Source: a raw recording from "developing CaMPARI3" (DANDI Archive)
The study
CaMPARI is a fluorescent calcium sensor that violet light converts permanently from green to red while calcium is high. Its fluorescence also dims reversibly on binding calcium, the opposite sign to GCaMP. CaMPARI1 and candidate variants were expressed in mice with viral vectors and compared by two-photon imaging of living visual cortex.

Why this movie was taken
It is one of many recordings made to compare variants. Mouse phpV9-4 (P60) expresses CaMPARI1 variant 9 from a PHP.N-capsid virus injected retro-orbitally. Imaging is at 950 nm, 120 µm deep by the recording's name, during visual stimulation (type and timing not stored). Left: fluorescence; a calcium rise darkens a cell. Right: same area, fall below each pixel's 85th percentile in this clip, in noise units (1 black, 20 white), so a calcium rise appears white. The clip covers 0 to 59.6 s in 150 frames, 0.4 s apart, each averaging 12 raw frames, with smoothing in time and space. It is a 172x172 px crop of a 512x512 field; crop and excerpt were placed using the authors' traces, so not a random sample. Scale not recorded; no motion or bleaching correction stated. Faint mottle is noise; tissue movement, bleaching, stray light or vessel shadows can also show. The picture may be rotated or mirrored.

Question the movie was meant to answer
Does fluorescence change during visual stimulation, and if so where, when and for how long?

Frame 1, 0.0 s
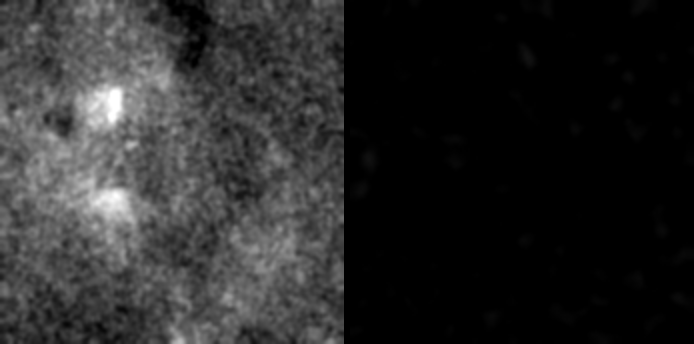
This is living mouse visual cortex, probably near the layer 1 to layer 2/3 border given the nominal 120 µm depth, where neuronal cell bodies sit in a felt of dendrites, axons and synapses (neuropil). When visual input drives such neurons to spike, voltage-gated channels admit calcium, which pumps and exchangers then clear over a second or so. CaMPARI1 variant 9 binds that calcium and dims, then recovers as calcium is released, so a firing cell should darken for as long as its calcium and the sensor's unbinding allow. Permanent photoconversion needs violet light, and none is mentioned here.

Two bright, compact patches are probably well-expressing neuron somata; their brightness reflects how much sensor they carry as well as how little calcium is bound. The diffuse glow around them is probably labelled neuropil plus out-of-focus cells, and the sharply dark gap is probably a blood vessel or its shadow, where no sensor lies.

At the start the tissue looks quiet: both patches are bright and the map of fluorescence falls holds only faint, scattered mottle at noise level, with nothing the shape of a cell. The sensor therefore sits near its high-fluorescence, low-calcium level for this clip, leaving room for a stimulus-driven dimming to show.

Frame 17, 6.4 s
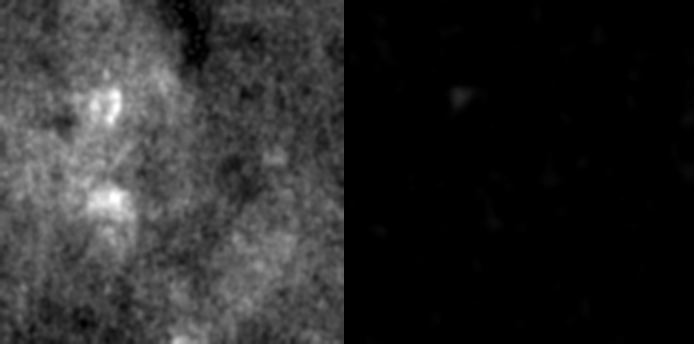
The neuron nearer the large vessel gap is probably starting a calcium rise. Its excess brightness over nearby neuropil first slips by about 15% between 3.2 and 4.0 s, holds there, then falls again from about 5.6 s; by 6.4 s roughly a quarter of it is gone. The fall map now shows a cell-sized patch about 6 noise units deep, larger and more coherent than the mottle. This is the sign expected if spiking lets calcium in and variant 9 binds it. The early step was too shallow to stand out in the map; it could be a first, weaker bout of firing.

The neuropil does not fall, and the second soma slips only slightly around 5 s before regaining its brightness, so bleaching or a field-wide loss of light is unlikely. The dimmed soma looks more ring-like, perhaps cytoplasm around a nucleus with less sensor. If this is activity, it involves one cell rather than the local population, and its link to the stimulus is unknown without timing.

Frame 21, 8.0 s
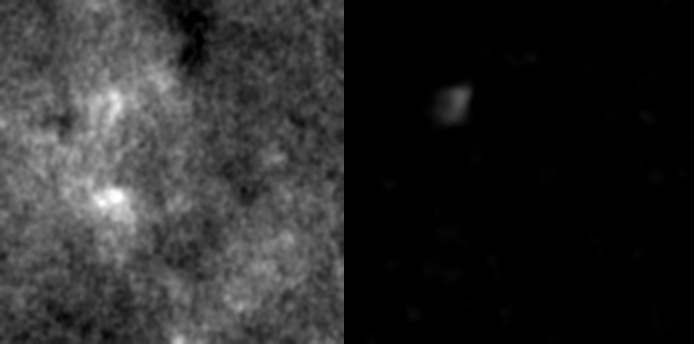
The neuron near the large vessel gap is dimming further, as expected if its calcium is still climbing or staying high while more variant 9 binds it. Between 6.4 and 8.0 s the deepest fall grows from about 6 to 10 noise units, and the soma's loss of excess brightness rises from about 25% to 40%. The fall begins on the vessel-facing side, and the far side then catches up, so most of the cell body takes part. This steady build-up over several frames makes a noise flicker unlikely and would fit repeated spiking, with calcium entering faster than it is cleared; slow sensor binding and temporal smoothing could also stretch it. The spread across the soma over about a second need not be a calcium wave, since brighter, sensor-rich parts would pass the noise first.

The second soma keeps its brightness and the neuropil shows no fall, so this is still a one-cell event. The tissue holds its position, which makes sideways movement an unlikely cause of the dimming.

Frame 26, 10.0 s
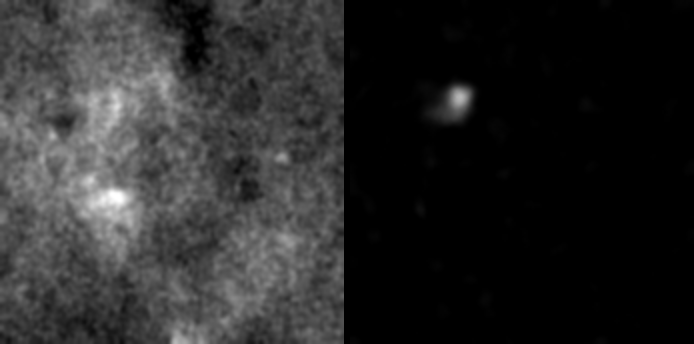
The neuron near the large vessel gap is still losing fluorescence, as expected if calcium entry keeps outpacing clearance and more variant 9 becomes bound. The deepest fall climbs from about 10 to 16 noise units between 8.0 and 10.0 s, and the soma has now lost about half of its excess brightness over the neuropil, without a clear plateau. After about 4 s of build-up, a single brief spike is an unlikely cause; sustained or repeated firing fits better, perhaps with slow sensor kinetics adding to it.

The deepening is concentrated at the vessel-facing side, where the bright rim has faded, while the opposite side stays weaker. That unevenness may reflect where the sensor is densest or how the soma crosses the focal plane, rather than a local calcium source. The second soma and neuropil show no comparable fall, so the response remains confined to one cell. The second soma's outline flickers, but its brightness and position hold, so tissue movement is not needed to explain the change.

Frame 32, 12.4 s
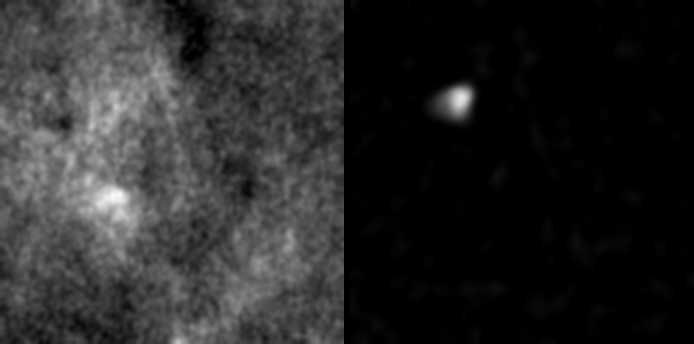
The neuron near the large vessel gap stays dim and its dimming is slowing, as if calcium entry and clearance were nearing balance. The soma pauses with nearly 60% of its excess brightness lost from about 10.8 to 12.0 s, then slips to about 63% by 12.4 s; the deepest fall creeps from 16 to about 18 noise units. The strongest fall remains on the vessel-facing side but covers more of the soma, whose rim now barely stands out from neuropil. If this is calcium, prolonged firing would be needed to hold the sensor bound, unless variant 9 releases calcium slowly. Purified CaMPARI1 releases it at about 0.29 per second, a time constant near 3.5 s (PMC6202339), but variant 9 may differ; approaching sensor saturation could also flatten the curve.

The second soma keeps its brightness, the small dark gap beside the dimmed cell keeps its depth, and the field stays in register. The tissue therefore gives no clear sign of moving, though a focal shift too small to alter these landmarks is not excluded.

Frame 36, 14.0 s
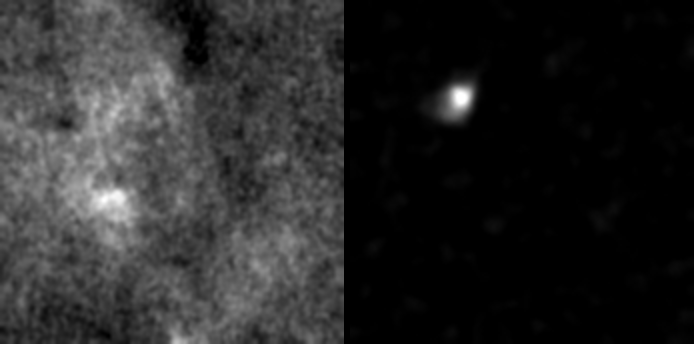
The neuron near the large vessel gap is close to a plateau, with a last deepening on its vessel-facing side. That side reaches the 20-unit ceiling by about 12.8 s and stays there, so further deepening at its centre is hidden, but the soma as a whole goes only from about 63% to 66% loss of excess brightness. Continued firing that roughly balances clearance would keep calcium high and variant 9 bound in this way.

The fall on the far side eases slightly around 13 s and is back by 14.0 s, a brief flicker rather than a separate recovery. Calcium normally spreads through a cell body in well under a second, so one would not expect the two sides to part for long, and they do not. Uneven sensor density or the way the soma crosses the focal plane probably sets the lasting difference in depth. The second soma stays bright and the neuropil shows no comparable fall, so there is still no sign of a population response.

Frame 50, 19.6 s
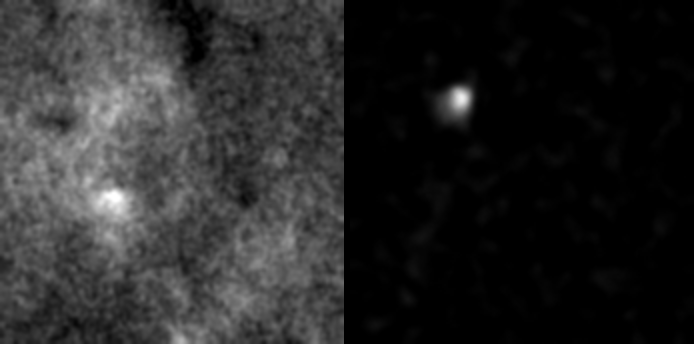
The neuron near the large vessel gap reaches its deepest dimming and then turns toward recovery. The soma stays about two-thirds below its resting excess brightness, dips to just over 70% lost around 16.4–17.2 s, and regains light steadily from about 18.8 s, reaching 58% lost by 19.6 s. Its vessel-facing centre leaves the 20-unit ceiling after 19.2 s. If this is calcium, firing probably kept variant 9 bound for several seconds and clearance is now starting to win. Slow calcium release can prolong the dimming, but release at the rate of purified CaMPARI1, with a half-time of about 2.4 s (PMC6202339), would not by itself hold a flat floor this long.

The far-side fall is strongest at the same time as the whole-soma minimum, around 16–16.8 s, so both sides now take part, as calcium filling one cell body would predict. The second soma stays bright and the neuropil shows no comparable fall, leaving the change confined to one cell.

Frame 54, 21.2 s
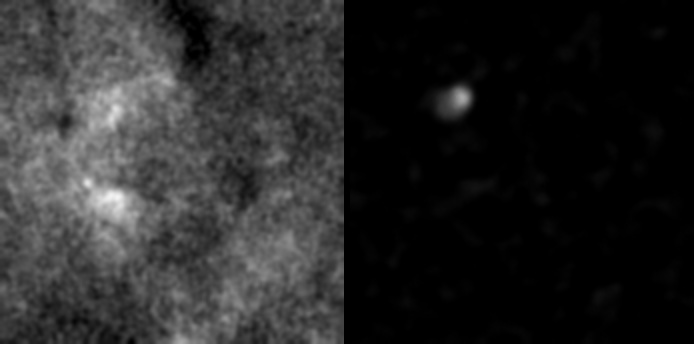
The neuron near the large vessel gap is now recovering, as expected if firing has slowed and its pumps and exchangers are removing calcium faster than it enters, letting variant 9 unbind and brighten. From 19.6 to 21.2 s the strongest fall eases from about 19 to 15 noise units, the soma's loss of excess brightness shrinks from about 58% to 45%, and parts of the soma stand out from neuropil again. The vessel-facing side, which dimmed most, recovers faster; the rest of the soma brightens more slowly, and the cell remains well short of its starting brightness.

A bright spot shows beside the second soma at 21.2 s, perhaps a process near the focal plane, but the second soma's own brightness, the small dark gap and the position of the tissue do not change in step with the recovery. A return to an earlier focal plane is therefore not needed to explain it. The second soma and neuropil still show no comparable fall.

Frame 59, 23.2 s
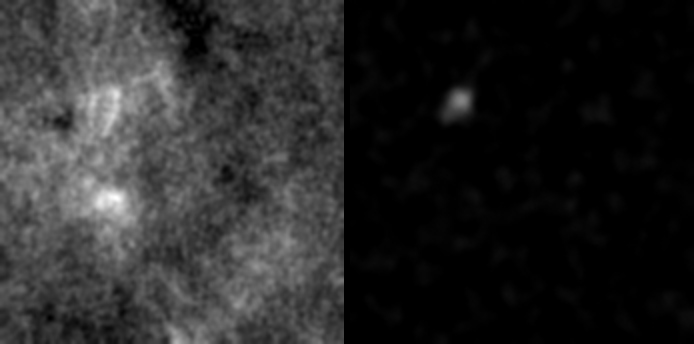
The neuron near the large vessel gap keeps recovering, as expected if calcium removal still outpaces entry and variant 9 is releasing bound calcium, but the pace has slowed. The recovery stalls and slightly reverses around 21.6–22.0 s before resuming. By 23.2 s the strongest fall has eased from about 15 to 13 noise units and the soma's loss of excess brightness from about 45% to 40%, a smaller change than in the previous 1.6 s. The far-side fall also weakens, so the recovery now involves more of the soma than at 21.2 s. Lingering firing or slow calcium release could explain the remaining dimming, and a brief new bout of spikes could explain the stall, though it is small.

Paired thin bright lines sharpen at the recovering neuron. They might be cytoplasm flanking a nucleus, or processes in the plane. The second soma and neuropil show no comparable fall, and the field stays in register while the cell recovers.

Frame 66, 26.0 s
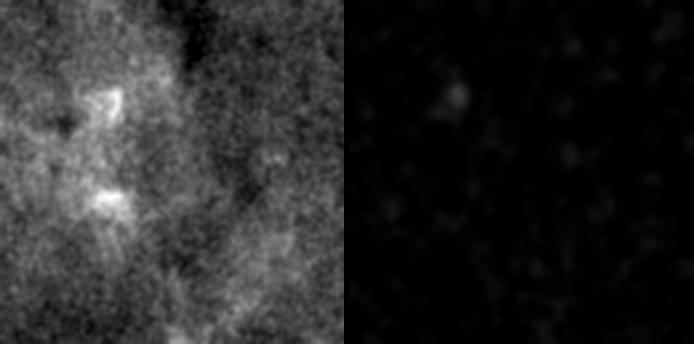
The neuron near the large vessel gap is about three-quarters of the way back to its resting brightness, as expected if firing has become sparse, clearance is bringing calcium down and much of the variant 9 in the soma has released it. The strongest fall stays near 13 noise units until about 24.4 s, then shrinks to about 8 by 26.0 s as the rim again stands out clearly from neuropil; the soma still lacks roughly a quarter of its excess brightness. The main fall began about 20 s ago, and recovery has already taken over 7 s. From its depth near 18.4 s the deficit took about 6.5 s to halve, against about 2.4 s for calcium release from purified CaMPARI1 (PMC6202339), so tapering firing or a slower variant probably stretches it.

The paired lines at the soma shorten into a compact, partly ring-like rim, probably sensor-filled cytoplasm around a nucleus coming back above the neuropil. The second soma stays bright and the neuropil shows no matching change, so a one-cell calcium event is the likelier reading, though not proven.

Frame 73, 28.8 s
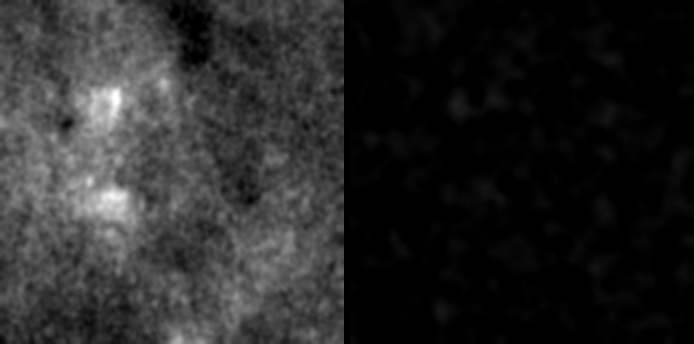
The neuron near the large vessel gap has recovered most of its brightness, as expected if firing has stopped or nearly stopped and clearance has freed most of the variant 9 in its soma. Its strongest fall holds at about 8 noise units until 27.2 s, then fades to nearly 6 by 28.8 s, close to the mottle, while the soma as a whole remains about 15% short of its excess brightness. A little calcium-bound sensor may therefore remain, through sparse firing or slow release. The vessel-facing rim, which dimmed most, is again the cell's brightest part. Such a large return makes bleaching or lasting loss of sensor an unlikely cause of the dimming, whose main part spans about 23 s.

Reversibility alone does not rule out movement, but a bright spot re-emerging beside the second soma is the only local change of note, while that soma's brightness and the dark gap beside the recovered cell hold steady. The second soma and neuropil still show no cell-sized fall.

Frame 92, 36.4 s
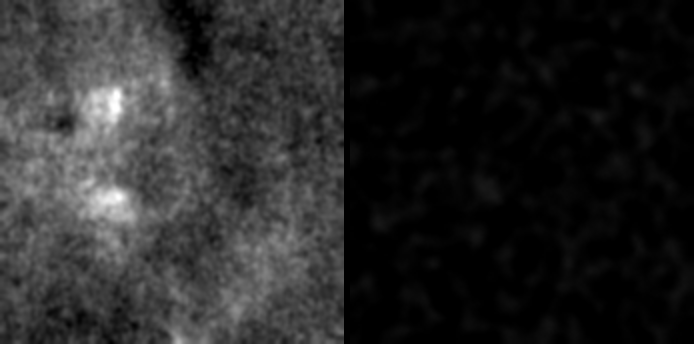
The neuron near the large vessel gap finishes its recovery only slowly, creeping up through this interval rather than sitting at rest. Its excess brightness lingers about 10–15% below rest until about 35.6 s, then rises to within about 7% by 36.4 s, although its fall can no longer be told from the mottle after about 29 s. Residual calcium, sparse continuing spikes or a slowly releasing fraction of variant 9 could leave such a tail. Its vessel-facing rim remains bright.

Neither the second soma nor the neuropil shows a cell-sized fall. The field as a whole has lost about 3% of its light since the start, evenly enough to suggest mild bleaching or slow drift rather than activity, and this gently raises the mottle. Sparse spiking could still occur below the noise, and without stimulus timing this could be a gap between stimuli or simply no response. The small changes in the spot beside the second soma come and go without dimming the first soma.

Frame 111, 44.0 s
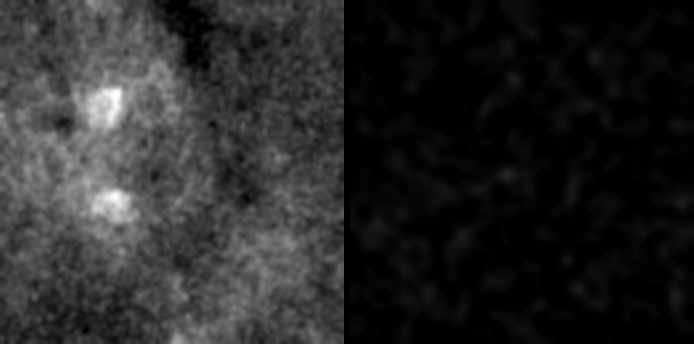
The neuron near the large vessel gap completes its slow recovery and then stays quiet. It regains the last several percent of its excess brightness by about 38 s and has held steady, within a few percent, for the 6 s since, so its variant 9 is probably back to mostly calcium-free. Counting this tail, the soma took about 20 s from its deepest point to return fully. Its bright rim around a slightly dimmer centre would fit sensor-filled cytoplasm around a nucleus. The second soma stays bright without a cell-sized fall, and the neuropil shows only mottle.

The long dimming has not recurred. If stimuli were repeated during this stretch, they did not evoke a comparable response here; the earlier event may have been tuned to one stimulus or spontaneous, and without timing these cannot be separated. The mottle strengthens gradually over the whole field as total light falls by about 3% from the start, which fits mild bleaching or slow drift; weak or sparse spiking could remain hidden in it.

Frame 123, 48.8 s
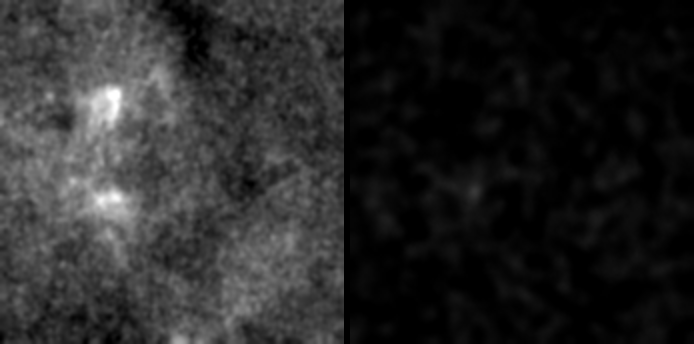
The neuron near the large vessel gap remains quiet, with no renewed calcium entry large enough to see. It has now held its full excess brightness, within a few percent, for about 11 s, so the variant 9 that was bound during its long dimming has stayed released. That persistence fits a neuron that is silent or firing too sparsely to move the sensor above the noise.

The second soma narrows to a small bright core by 48.8 s, and a faint process trails from it on the side away from the first neuron, perhaps a dendrite crossing the focal plane. A weak fall appears at this soma from about 47.6 s and settles at its edge, about 8 noise units deep against mottle peaks of 5 to 6, and the cell's excess brightness slips by about 5%. It could be the start of a small calcium rise, but it is shallow, and gradual bleaching or a slight focal shift is at least as likely. The neuropil shows no coherent fall beyond the slow field-wide loss, so there is still no population response.

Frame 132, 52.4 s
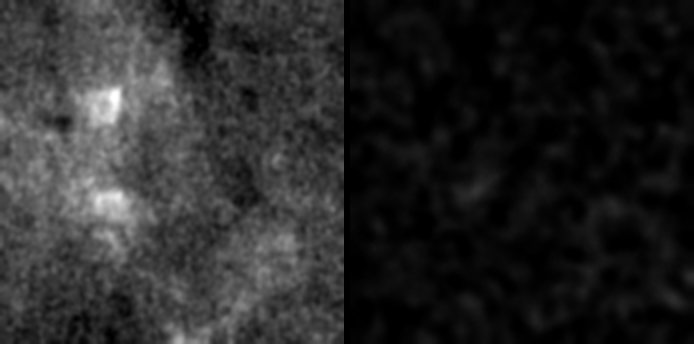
The neuron near the large vessel gap ends its quiet stretch with a faint new dimming. It holds full brightness until about 51.2 s, then its excess brightness slips by about 6% at 52.0 s and 10% at 52.4 s, beyond its usual scatter of about 2%, although the fall map cannot yet separate this from mottle. It may be the first sign of renewed calcium entry loading variant 9, beginning on the vessel-facing side, but so small a change is not yet secure.

The weak fall at the second soma's edge peaks at about 8 noise units around 49.2 s, sinks into the mottle of about 6 units by 51.2 s, then returns as a streak of about 7 units at that edge by 52.4 s. It does not build up or fill the cell body as the first neuron's fall did, so it is probably noise, slow light loss or slight movement; a very small response cannot be excluded. The second soma broadens into an arch, and the neuropil shows no coherent fall.

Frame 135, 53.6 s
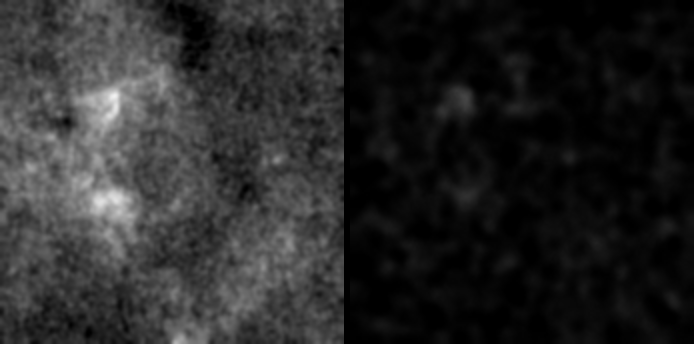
The neuron near the large vessel gap is entering a second dimming, probably a second calcium rise, as expected if renewed spiking lets calcium in faster than it is cleared and variant 9 begins to bind it. The loss of excess brightness that began about 52 s grows from about 14% at 52.8 s to 26% at 53.6 s, and the fall map shows a coherent, cell-sized patch of about 9 noise units, clear of the mottle. The closed rim has opened and faded except on the vessel-facing side. The vessel-facing side starts first and the far side catches up, as in the onset of the long dimming.

A thin process running from this soma toward the vessel sharpens for a moment at about 52.8 s, perhaps a dendrite in the plane. It brightens rather than dims, so it gives no sign of calcium spreading into it, and a slight focal shift could add to the picture. The second soma keeps only its weak edge patch, and the neuropil shows no coherent fall.

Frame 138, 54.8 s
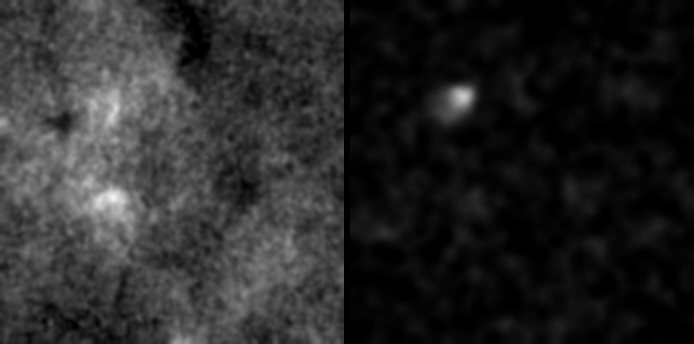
The neuron near the large vessel gap is now clearly in a second dimming, as expected if renewed firing drives calcium in well ahead of clearance and loads more variant 9. The fall on its soma climbs at every step, from about 9 noise units at 53.6 s to 17 at 54.8 s, and the cell's loss of excess brightness from about a quarter to nearly a half. The first event took about 4 s to go from one-eighth to nearly half lost; this one took roughly 2 s, which would fit denser firing and suggests that slow sensor binding alone did not set the earlier pace.

The deepest fall again lies on the vessel-facing side, where the rim has lost most of its brightness, probably because sensor-rich cytoplasm lies there. The thin process toward the vessel returns to its usual faintness. The second soma stays bright, its edge streak sinks into the mottle, and neuropil shows no coherent fall, so the change is again confined to one cell.

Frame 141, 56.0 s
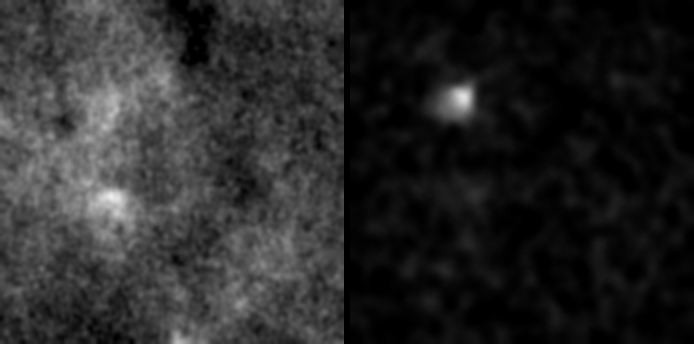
The neuron near the large vessel gap is still dimming, but more slowly, as expected if calcium removal is catching up with entry. The strongest fall rises from about 17 to 18 noise units by 55.2 s and peaks just under 19 at 55.6 s, much less per step than during the onset, while the soma's loss of excess brightness goes from about 47% to 54%. The first event slowed near the same depth before going further, so the sensor is probably not saturated here.

The weaker, far-side fall now strengthens too, so more of the soma takes part, which fits calcium filling the whole cell body. A very faint streak near the vessel-facing corner stays within the mottle, too weak to read as calcium in a dendrite.

The second soma has a broad, shallow fall of 7 to 8 noise units around 55.2–56.0 s, slightly above the mottle, but it stays bright and shows nothing like the first cell's change. Gradual bleaching, noise or a very small response could produce this. The neuropil shows no coherent fall.

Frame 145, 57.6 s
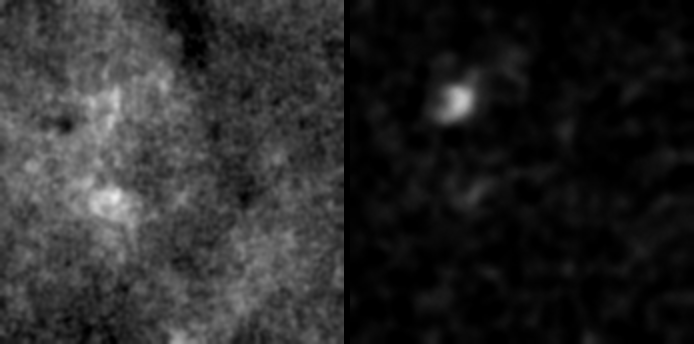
The neuron near the large vessel gap has reached a plateau, as expected if calcium removal now roughly matches entry while firing continues. The strongest fall eases from about 18 to 17 noise units, but the far side deepens slightly, so the soma as a whole stays at its lowest, about 55% of its excess brightness lost at 57.2–57.6 s. Because the first event went deeper, to just over 70%, complete sensor saturation is an unlikely explanation; calcium probably settles at a lower level this time.

The fall reshapes into a crescent by 57.6 s, perhaps cytoplasm with calcium-bound variant 9 curving around a nucleus. The streak from its vessel-facing corner briefly reaches about 7 noise units, barely above the mottle, so calcium in a proximal dendrite is possible but not shown.

The second soma's edge patch reaches about 9 units around 57.2 s, its strongest so far and above mottle peaks near 6, then becomes a streak without filling the cell. A small local response cannot be excluded, though slow light loss or a slight focal shift would also do. Neuropil shows no coherent fall.

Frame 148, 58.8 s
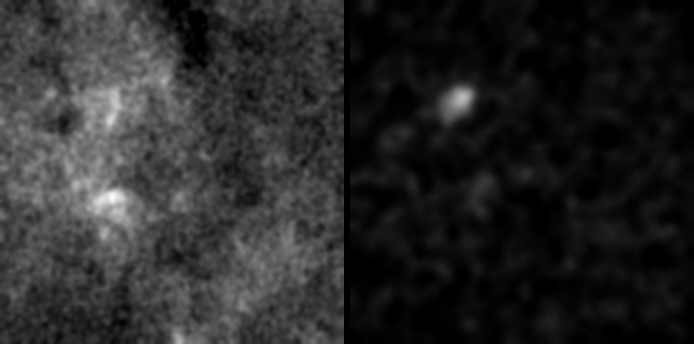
The neuron near the large vessel gap remains strongly dimmed but eases, as expected if firing is tapering and calcium removal begins to outpace entry, letting some variant 9 unbind. Its strongest fall slips only slightly, from about 17 to 16 noise units, but the soma as a whole recovers from about 55% to 45% of its excess brightness lost, mostly between 57.6 and 58.4 s, on both its vessel-facing and far sides. It then holds level to 58.8 s, so this is a partial step; the first event also recovered with pauses.

The crescent closes into a compact oval, and the streak toward the vessel is back in the mottle by 58.4 s, so the nucleus outline and dendritic calcium suggested at 57.6 s now look weak. The second soma keeps its weak edge patch, about 8 units against mottle of 6 to 7, while its overall brightness rises slightly. Neuropil shows no coherent fall, so the clear response is still confined to one cell.

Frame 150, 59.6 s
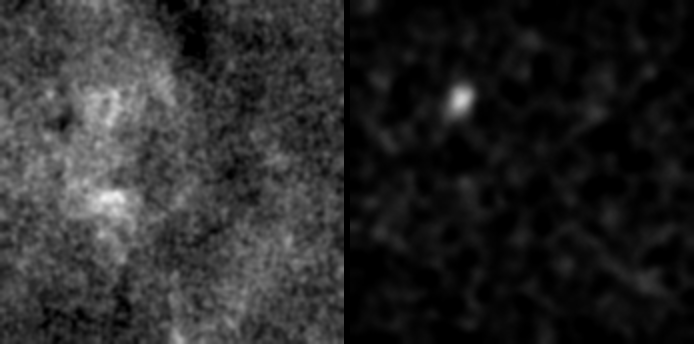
The neuron near the large vessel gap is still in its second dimming as the clip ends, as expected if continued firing keeps calcium high enough to hold variant 9 bound. The soma as a whole stays at about 44–45% of its excess brightness lost, so the partial easing seen by 58.8 s has held without going further. Its strongest fall edges up from about 16 to 17 noise units, but the image is noisier in the last frame, so this need not mean fresh calcium entry. The far-side fall continues to weaken while the vessel-facing side stays deep, which narrows the affected area.

The second soma shows no fall clear of the mottle, and neuropil shows no coherent fall. One cell therefore dimmed twice, for about 23 s plus a slow tail and then for over 7 s without recovering by the end, with roughly 14 s at full brightness between. The second soma's brightness and the tissue's position held through both, so repeated calcium rises are much the likelier reading. Without stimulus timing they cannot be called visual responses, and a small local focal effect is not excluded.

